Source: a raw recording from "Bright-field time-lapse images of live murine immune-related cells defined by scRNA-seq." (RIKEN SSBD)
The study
The depositors filmed single live mouse cells, then isolated each with an automated cell picker and assigned its type by single-cell RNA sequencing. One set covers three cell lines (T cell, leukemia, hematopoietic progenitor); the other covers primary blood CD4+ T, CD8+ T and B cells.

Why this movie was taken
It is one of many recordings pairing a cell's appearance over time with its sequenced type; it was not chosen for any event and may be uneventful. This cell was assigned to the leukemia line. The three lines were apparently imaged as a mixture (inferred from the file name). Greyscale bright field, one focal plane, Nikon Ti2-E inverted microscope, 20x objective; no reporter, and brightness is optical contrast that depends on focus. 30 frames, 1 min apart, 0 to 29 min. The field is a 32 x 32 µm crop, enlarged 4x (bicubic) to 0.08 µm per pixel, with fixed contrast and no averaging. The crop appears re-centred on the cell in each frame, so travel cannot be read. No treatment is recorded; medium, temperature and substrate are unknown.

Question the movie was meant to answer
What do the outline, size and internal texture of this cell look like over 29 min, and do they change?

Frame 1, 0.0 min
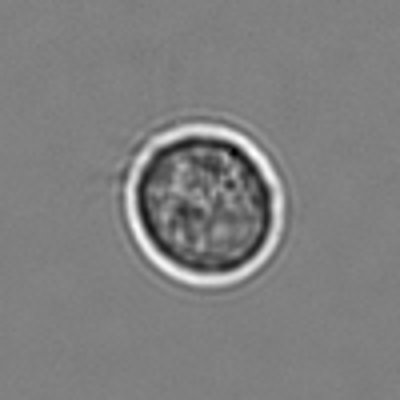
This is a single mouse leukemia-line cell, a transformed blood-cell precursor. Cells of this kind typically grow in suspension, with a large nucleus, a thin rim of cytoplasm packed with ribosomes, mitochondria and vesicles, and a contractile actin cortex under the membrane. Cortical tension pulls an unattached cell toward a sphere. Local changes in actin or in membrane-cortex attachment can raise ruffles, blebs or a uropod, while motors and thermal or active stirring shuffle the organelles. The recording asks how much of this shows in outline, size and texture over half an hour in a cell whose identity comes from sequencing; nothing is being perturbed, as far as recorded.

At the start the cell is a rounded, slightly oval body of about 10.4 by 11.6 µm, its long axis running from upper left to lower right, with a continuous, sharply refracting edge. That suggests an intact membrane and a cortex under fairly even tension, though a still image cannot prove viability. The cell has no clear bleb, lamellipod or tail, but two or three faint threads, 2-3 µm long, stand out from its upper left margin. They are probably filopodia or membrane tethers; in detached tumour cells of other kinds, similar fine processes can be microtubule-based (PMC4467435). The interior is coarsely granular, with small dense bodies near one margin and deeper in, probably vesicles, lipid droplets or other organelles. A smoother patch toward the lower side could be part of the nucleus, but no nuclear border is resolved. I see no cleavage furrow, so the cell is not in cytokinesis; earlier mitosis cannot be excluded.

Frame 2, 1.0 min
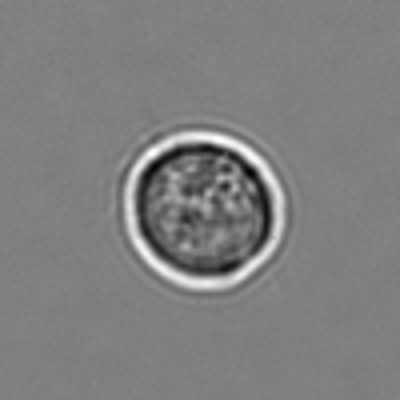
The cell turns slightly as its cortex deforms in one place. Over this minute the internal texture shifts together by about 8° counter-clockwise, so part of the organelle movement is the whole cell turning. Meanwhile the margin beside the smoother region straightens into a short flat facet ending in a blunt corner, yet the diameter stays near 11-12 µm and the edge remains continuous. An in-plane turn alone would not flatten the margin, so the facet probably reflects a local difference in actomyosin tension or membrane-cortex attachment, although an accompanying tilt of an uneven cell could add to it.

Inside, the texture stays coarsely granular. The dense body that sat against the margin is no longer there, and two dense bodies now lie close together just inside it. One probably was the deeper body seen before, and the other may be the marginal body moved inward by about 1 µm. A turn in the image plane would not carry it inward, so motor transport, cytoplasmic stirring, a tilt or a focus shift is needed as well. The threads at the upper left have shrunk to a short stub or left focus. The cell has formed no bleb or furrow.

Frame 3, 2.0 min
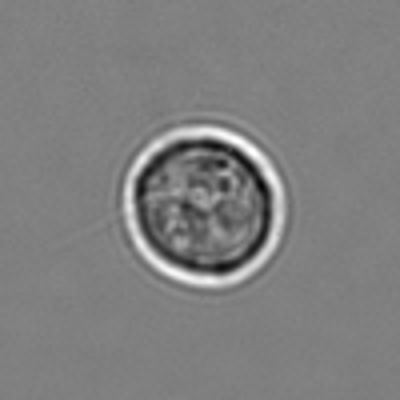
The cell has rounded up again: the facet and blunt corner beside the smoother region have relaxed into a nearly even curve, with the diameter still 11-12 µm. A cortex under tension would be expected to recover this way once a local imbalance in actomyosin pull or membrane attachment fades. The interior turns back by only about 3°, so in-plane rotation does not explain the change, though a small tilt remains possible. Either way, the facet was short-lived rather than the start of a protrusion or furrow.

The two dense bodies persist as a pair, the outer one displaced by roughly 0.4 µm and the inner nearly in place, so at least these organelles seem to stay in the same neighbourhood. Elsewhere the fine granules have given way to broader, smoother patches. The refracting rim is no thicker or dimmer than before, so a general refocusing is not evident; organelle mixing or a slight tilt is the likelier cause.

A faint thread about 5 µm long now lies beside the left margin, pointing toward the cell. It is probably a membrane tether or filopodium, like those seen at the start, although its attachment is hidden by the bright rim.

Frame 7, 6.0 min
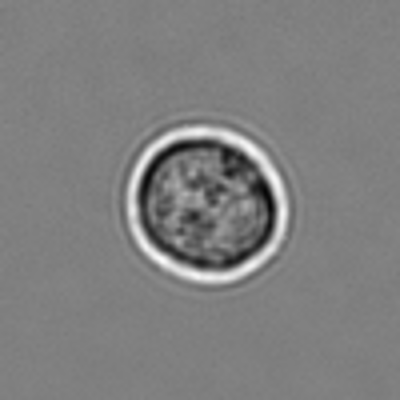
The thread now looks like part of the cell, probably a thin membrane tether or filopodium trailing in the medium. It stays pointed roughly radially while swinging about 45° around the margin between 2 and 4 min, then is no longer clear. An unrelated fixed fibre would not pivot this way. The organelles do not turn with it, so whole-cell rotation in the image plane is unlikely; its base may slide in the fluid membrane, or local flow may sweep it. Its loss could mean retraction or leaving focus.

The outer dense body reaches the cortex by 4-5 min while the inner one stays nearly in place. By 6 min dense material clusters against that margin, though sharper granules elsewhere suggest a focus change, so the bodies' identities become uncertain. A smoother region persists beside the lower margin, consistent with an off-centre nucleus. Shallow facets come and go at a steady 11-12 µm diameter, fitting local cortical fluctuations rather than swelling or division.

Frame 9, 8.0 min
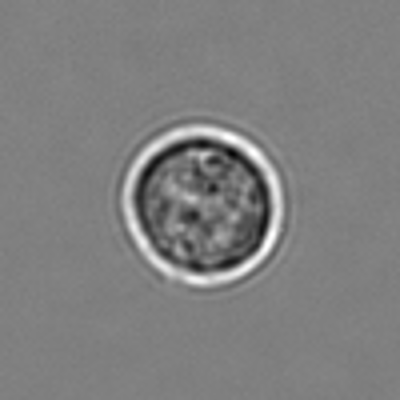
The cell is relaxing back to a nearly round shape: the shallow facets seen at 6 min even out by 8 min while the diameter holds at 11-12 µm. This again fits cortical tension restoring the outline. A small irregularity with a faint nub appears on the lower margin at 7 min and remains at 8 min. It could be a tether base or a tiny bleb, but no thread is resolved and its link to the earlier one is a guess.

Organelle motion looks uneven. The dense cluster under the cortex loosens to one compact body at 7 min, then to a paler, ring-like structure about 0.8 µm farther along the margin, possibly a vesicle or droplet. Two deeper bodies stay within about 0.5 µm, arguing against a large whole-cell turn. Dense-to-ring changes can also come from focus. The smooth region has become patchier, so its reading as nucleus is weaker.

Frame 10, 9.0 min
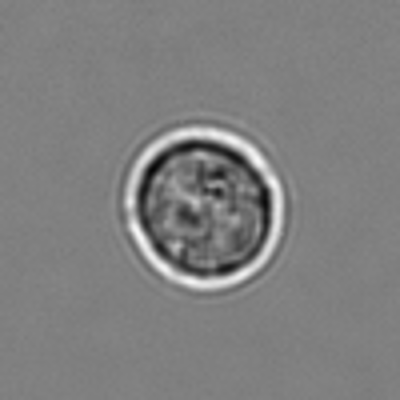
The cortex is again deforming in one small place while the rest of the cell stays round. A flattening ending in a blunt shoulder has formed on the upper right margin, where the edge was smoother a minute ago, and the diameter has not changed measurably. A local change in actomyosin pull or membrane-cortex attachment would do this, as would a small ruffle or incipient bleb. One frame cannot tell these apart, and nothing extends into the medium. The nub on the lower margin is gone, so it was short-lived or has left focus; no thread is visible.

The cell also turns back clockwise by about 6°, which accounts for roughly 0.2 µm of movement of the deeper body beside the ring. The ring-like body has become compact and dense again and sits roughly 0.9 µm farther from the cortex, close to that deeper body. A turn in the image plane cannot carry it inward, so this looks like local organelle movement or a small tilt on top of the rocking. If it is the same body, its ring-like look was probably a focus effect, which weakens the earlier suggestion of a vesicle or droplet.

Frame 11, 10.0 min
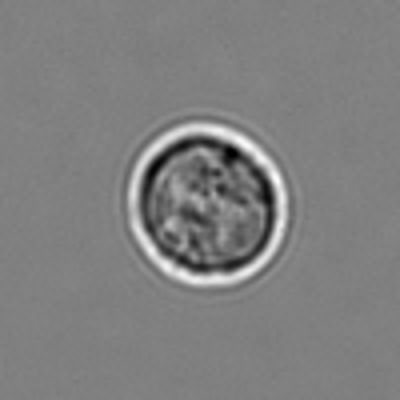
The cell keeps its upper right cortex flattened: the blunt shoulder seen at 9 min has softened, but the flat stretch beside it remains, at unchanged diameter. It has not grown into a bleb or ruffle, which favours an inward pull or altered membrane attachment lasting more than a minute. The lower margin is now faintly scalloped, possibly more of the same fluctuation, but too slight to call a protrusion.

A compact, very dense body now sits against the cortex beside the flattened stretch, where none was distinct at 9 min. The two deeper bodies are still there, smaller and shifted by about 0.5 µm or less, so neither obviously supplied it. A third organelle may have moved along the cortex or risen into the focal plane. This makes it less certain that the earlier ring-like body moved inward to become one of the pair. More fine granules are visible around the pair, which could reflect axial movement as well as organelle mixing. The interior turns counter-clockwise by about 4°, reversing most of the previous turn, so over these two minutes the cell has rocked slightly rather than rotated steadily. No nuclear border emerges.

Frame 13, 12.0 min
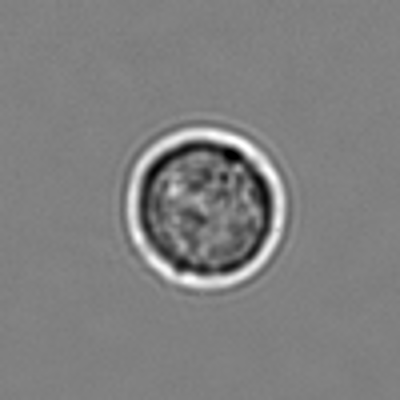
The cell's upper right cortex pulls further inward and then relaxes. The flattening already present at 9-10 min deepens at 11 min into a slight dent with a blunt shoulder, then eases by 12 min with no measurable change in diameter. This looks like one stretch of cortex held under a fluctuating pull for several minutes, from recurring contractility or weak membrane attachment, rather than a single brief imbalance. The interior turns by only about 2°, so in-plane rotation does not explain it. Nothing bulges outward, so this still is not an established bleb.

The dense body stays beside that dent for all three frames, flattening against the margin. It may be an organelle held near the cortex, but because it lies beside the shoulder it could also be a membrane fold seen edge-on. A second dense spot appears at a small notch on the lower margin at 12 min, which makes the fold idea more plausible there too. A very faint streak outside the lower left margin at 12 min may be another thin process.

Deeper in, one of the paired bodies remains distinct at 12 min while the other fades, perhaps out of focus. A dark streak near the centre barely moves, in keeping with little rotation.

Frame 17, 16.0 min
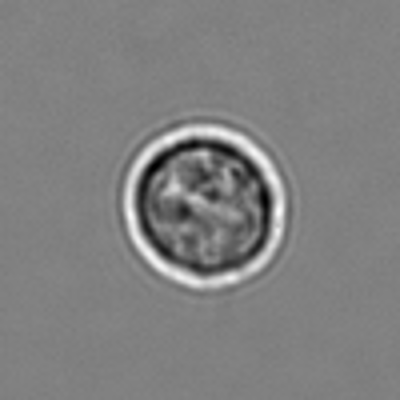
The cell's cortical deformation peaks and then relaxes. The upper right shoulder is sharpest at 13 min and has largely flattened out by 14 min. The dense body beside it goes at the same time, which favours a membrane fold or edge refraction over the organelle held at the cortex that I considered earlier. A new dense patch then lies roughly 60° around on the right margin, with a blunt corner beside it by 15 min, and both soften by 16 min. This is probably a second local contraction. A deformation travelling along the cortex is possible, but one-minute sampling cannot show it. The diameter stays at 11-12 µm, and no bleb or furrow forms.

The cell is putting out several fine processes. At 14 min a thread about 3 µm long points outward at the upper left, and two or three fainter, shorter ones stand off the lower left margin. At 15 min short threads lie along the bottom, one meeting a break in the refracting rim, which supports attachment; they are barely visible by 16 min. They are probably tethers or filopodia.

Two deep bodies stay within about 0.8 µm from 14 to 16 min and the texture as a whole does not turn, so the cell is not rotating in plane. A third sharpens at 15 min, then fades nearly in place, probably through focus.

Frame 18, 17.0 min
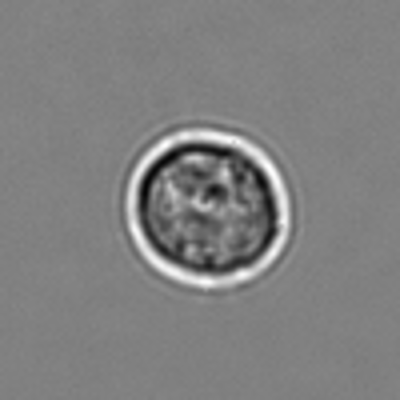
The cell turns as a whole: over this minute its texture shifts counter-clockwise by about 11° all the way round, and the long axis of its slightly oval outline swings the same way. A rounded, loosely held cell could be turned by local flow, by a tether pulling off-centre or by its own cortical activity; the movie does not show which.

The cortex is also deforming mildly. The slightly pointed lower margin seen at 16 min has rounded off, while the upper right margin has straightened into a facet with a faint kink. A low corner remains on the right margin. The facet still overlaps the stretch where the dent came and went from 9 to 13 min, allowing for the turn. The cell is about 0.6 µm broader than tall, but this comes mostly from turning an oval outline rather than from polarisation, and it forms no bleb or furrow.

The organelles do not all follow exactly. One deep body moves about 0.6 µm, only partly as the turn predicts, and looks denser, while a smaller one near the upper right cortex holds its place. The left deep body, distinct from 14 to 16 min, is lost, and dense spots sharpen near the lower margin. Some tilt or axial movement probably accompanies the turn.

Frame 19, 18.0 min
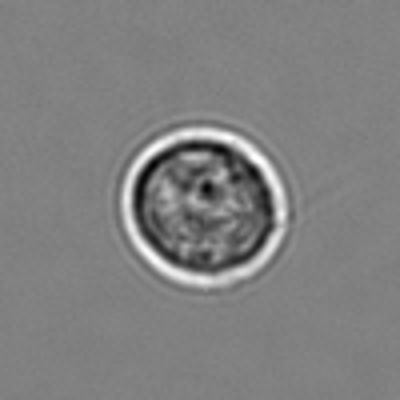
The cell probably has a thin tether or filopodium anchored at its right cortical corner. A faint thread about 5 µm long now lies in the medium, and its line traces back to that corner, which was already there at 17 min and is now sharper. The thread leans well away from the radial direction, as a flexible process might. Its junction with the membrane is hidden by the bright rim, so attachment remains unproven. If it is attached, pull at its base or local actin anchoring could help hold the corner. It may have just extended or simply entered focus.

The upper right facet persists, supporting a stretch of cortex prone to deformation, while the cell stays about 11 µm across. The turn seen a minute ago has paused: the texture keeps its orientation and is among the least changed of any minute so far. The central dense body becomes more compact and shifts only about 0.2 µm, and the smaller body near the upper right cortex also barely moves, so the organelles are largely holding their places.

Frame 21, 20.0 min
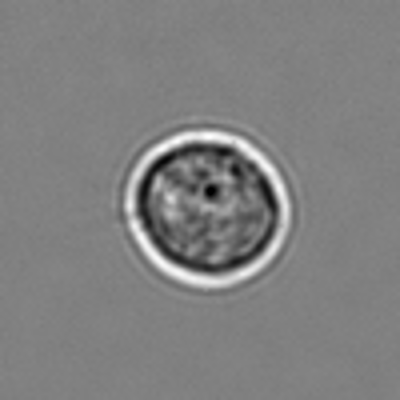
The cell's upper right cortex goes through another inward pull and partial recovery. At 19 min the facet deepens into a shallow dent between two blunt shoulders, and by 20 min one shoulder has rounded off and the dent has eased to a mild flattening at unchanged diameter. This recurrence close to the earlier site strengthens the case for a stretch of cortex with repeated contractility or weak membrane attachment, though slight rocking of an uneven cell remains possible. Two dense spots flank a bright one beneath the dent at 19 min, and only one dense spot is distinct afterwards. The extra contrast may come partly from folded membrane.

The right-hand thread does not vanish at once: at 19 min a shorter thread stands slightly farther counter-clockwise and at a steeper angle, and by 20 min it is gone. The right corner softens over the same time, which fits a tether that swings and is then released or retracted, but does not prove one. A very faint streak now lies outside a small notch on the left margin, possibly another tether.

The cell begins to turn counter-clockwise again, by about 5° between 19 and 20 min. The central dense body fades, then sharpens close to its place, so focus or axial motion is likelier than a change in the organelle itself.

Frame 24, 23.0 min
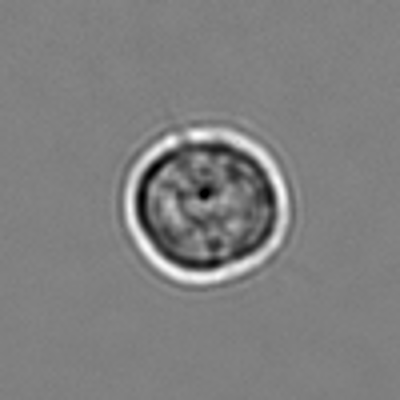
The cell is turning slowly as a whole while its cortex goes on deforming. From 20 to 23 min its texture shifts counter-clockwise by about 3-5° each minute, some 12° in all, and the long axis of the oval outline swings the same way. The central dense body moves about 0.6 µm around the cell's centre in that direction, as a turning cell requires.

A shoulder with a dense patch beneath it lies on the right margin at 21 min. The patch thins by 22 min as dense contrast appears lower down, and by 23 min the lower right margin is flattened while the upper right has rounded out, all at 11-12 µm across. This shift runs against the turn, so rotation does not carry it. Separate local pulls, or a contraction travelling along the cortex, could each explain it at this sampling.

The left margin bears a faint 5 µm thread at 21 min that stays near the same place to 22 min and is barely visible at 23 min, supporting the possible tether noted at 20 min. At 23 min a short thread meets a gap in the refracting rim at the upper left, good evidence that these processes attach to the membrane, and another stub stands off the lower right. A dense body near the lower margin sharpens, probably partly through focus.

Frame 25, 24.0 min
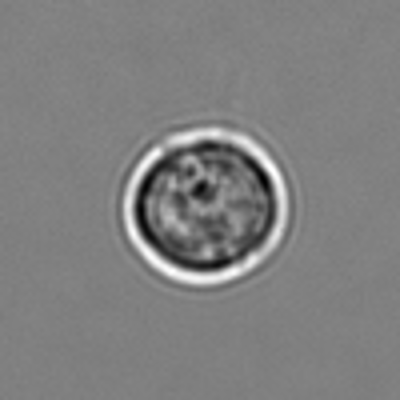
The cell makes another clear turn: its texture shifts counter-clockwise by about 11° within the minute, at an unchanged 11-12 µm. The gap in the refracting rim, where a thread met the cell at 23 min, moves the same way by 1.5-2 µm along the margin. The turn would carry a mark on the membrane just over 1 µm, so it explains most of this, and sliding of a tether base is not required.

The lower right facet seen at 23 min has mostly rounded out, leaving a small notch farther round in the direction of the turn, while the upper left margin flattens slightly. Local cortical pull or altered membrane attachment probably adds to what the turn moves, since these features shift by somewhat more than the interior.

A fine process about 3 µm long now stands off the top of the cell, again probably a tether or filopodium; none is clear at the gap itself.

The central dense body shifts about 0.5 µm and broadens, with a paler lobe beside it, perhaps a neighbouring organelle entering focus. A small body toward the upper left cortex sharpens. The shifts differ somewhat in size, so local organelle movement or a slight tilt accompanies the turn.

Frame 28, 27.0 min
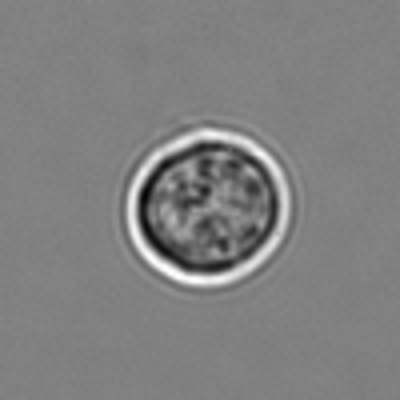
The cell is holding its upper left cortex flat for longer than most earlier pulls. From 24 to 27 min the slight flattening becomes a straight facet 4-5 µm long ending in a blunt corner at the top, with a shallow dip beside that corner at 26 min. Sustained actomyosin pull or altered membrane-cortex attachment could do this. The counter-clockwise turn has stopped, with the texture moving by no more than about 4° over these three minutes, so the facet now stays in place. The lower right notch smooths within a minute, and a smaller flattening appears at the lower left by 27 min, so local cortical changes continue at a steady 11-12 µm diameter.

The rim gap stays near the end of the facet at 25 min and closes by 26-27 min. No thread is resolved at the gap itself, although a stub of 1-2 µm stands just outside the facet at 25 min, so both a membrane fold and a short tether remain possible.

The central dense body gains an arm at 26 min and looks like a cluster of smaller bodies by 27 min, without leaving its place. It was probably several neighbouring organelles, now dispersing slightly or better resolved. A lower dense body stays within about 0.5 µm from 25 min onward, in keeping with the halt in rotation.

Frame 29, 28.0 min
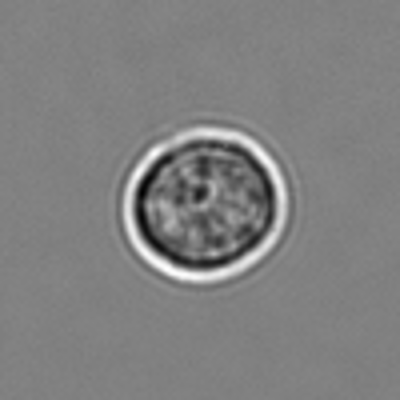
The cell's upper left cortex is partly giving up its facet. The blunt corner at the top has rounded off within a minute, and the straight stretch has broken into a shallow notch between two gently curved parts. The upper right margin has meanwhile straightened into a short facet with a blunt shoulder. Because the cell turned by roughly 40° between 16 and 24 min, this is probably not the piece of cortex that dented at 9-13 min; it would then have faced the right side. So pulls can arise at more than one place on the cortex, with actomyosin pull or membrane attachment easing in one and rising in another, though a slight tilt could contribute. The cell is a few tenths of a micrometre shorter top to bottom, too little to call shrinkage, and shows no bleb, clear tether or furrow.

One compact dense body stands out again from the central cluster, with smaller bodies to its left. It and the lower dense bodies keep their places relative to the outline within about 0.5 µm, so the dispersal I suggested at 27 min now looks less likely than focus or small axial movements. The upper right bodies fade in place, probably for the same reason.

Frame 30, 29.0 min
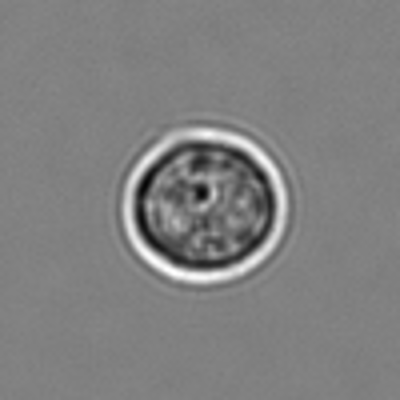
The cell pulls its upper left cortex straight again: the notch seen at 28 min has smoothed into a facet ending in a blunt corner near the top, while the upper right shoulder rounds out. My 28 min reading that this stretch was giving up its facet was therefore premature; actomyosin pull or membrane-cortex attachment there probably fluctuates, although a slight tilt could contribute.

The central dense body becomes darker and more compact without leaving its place. Its left neighbours and the lower bodies blur nearly in place, while a dense patch broadens beneath the top margin. The texture does not turn over this minute, so small axial movements or refocusing suit these changes better than rotation.

Over 29 min the cell stays a rounded, slightly oval body of 11-12 µm, with repeated shallow cortical deformations, brief fine processes and shifting granular texture. It hardly turned before 16 min beyond small rocking, rotated counter-clockwise by roughly 40-50° between 16 and 25 min, then held its orientation. It shows no sustained polarisation, established bleb, swelling or cleavage furrow. The contrast alone cannot identify its organelles or prove viability.

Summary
This single leukemia-line cell behaves as a rounded, slightly oval body whose contractile cortex holds its shape while yielding briefly in small places, and which turns as a whole in the second half. Actomyosin pull or changing membrane-cortex attachment probably raises each facet, and cortical tension then rounds it out, although slight rocking of an uneven cell could contribute. The cell formed a facet at 1 min and lost it by 2 min. Its upper right cortex stayed flattened or dented, with varying depth, from 9 to 13 min and dented again at 19 min. Deformation then appeared at the lower right (22-23 min) and lasted longest at the upper left (24-27 min, again at 29 min). Fine threads, probably membrane tethers or filopodia, came and went from the first frame to about 25 min. The cell rocked by a few degrees early on, then rotated counter-clockwise by roughly 40-50° between 16 and 25 min, fastest at 16-17 and 23-24 min (about 11° per minute), and stopped. Organelles moved partly with this turn and partly on their own or through focus. No furrow, established bleb or sustained polarisation appeared.

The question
The movie answers this partly. Outline: the cell remains rounded with a continuous margin, most nearly circular around 12-14 min apart from local dents, and visibly faceted at 11, 13, 19, 23 and 29 min. Size: its mean diameter at the inner edge stays at 10.8-11.0 µm, so neither swelling nor shrinkage is supported. Its long axis exceeds its short axis by roughly 1 µm for most of the recording; the cell becomes about 1 µm broader than tall by 23-29 min mainly because that oval has turned from an oblique to a nearly horizontal position. Texture: the interior stays granular but its pattern changes, from scattered fine granules at 0 min to broader patches at 16 min and one prominent dense body at 23 and 29 min. Much of the change after 16 min is rotation. The refracting rim keeps its width, so large refocusing is unlikely, but tilt and axial organelle movement are mixed in, and organelle identity, nuclear position and viability remain unresolved. Three other recorded cells of this line are elongated, with large protrusions, so this quiet rounded state is only one of the forms the line takes.

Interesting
1. The upper right cortex deforms over several minutes (9-13 min) and again at 19 min. It could have recurrent contractility or weak membrane attachment. I am moderately sure of the recurrence, but not of the cause; the facet there at 28 min is probably different cortex, brought round by the turn. Imaging labelled actin and myosin in 3D every few seconds, with and without myosin inhibition, would separate contraction from rocking.

2. Thin threads come and go around the margin, clearest at 0, 2-4, 14-15, 18-19 and 21-24 min. They could be tethers, filopodia or, as in detached breast tumour cells (PMC4467435), microtubule-based processes that probe or briefly hold the surroundings. I am fairly confident that some belong to the cell, since threads meet breaks in the rim at 15 and 23 min, but attachment is not proven. A membrane dye with actin and tubulin reporters would test this.

3. The cell turns by roughly 40-50° in about nine minutes without being carried off: it stays within about 1 µm of the faint fixed background pattern. A central dense body, a lower dense body and the oval outline all swing the same way, so I am confident of the turn but not of its cause. Local flow, an off-centre tether or the cell's own cortical activity could drive it. Tracer beads in the medium and labelled cortex would separate these, and DNA, lipid and lysosome dyes would identify the bodies.

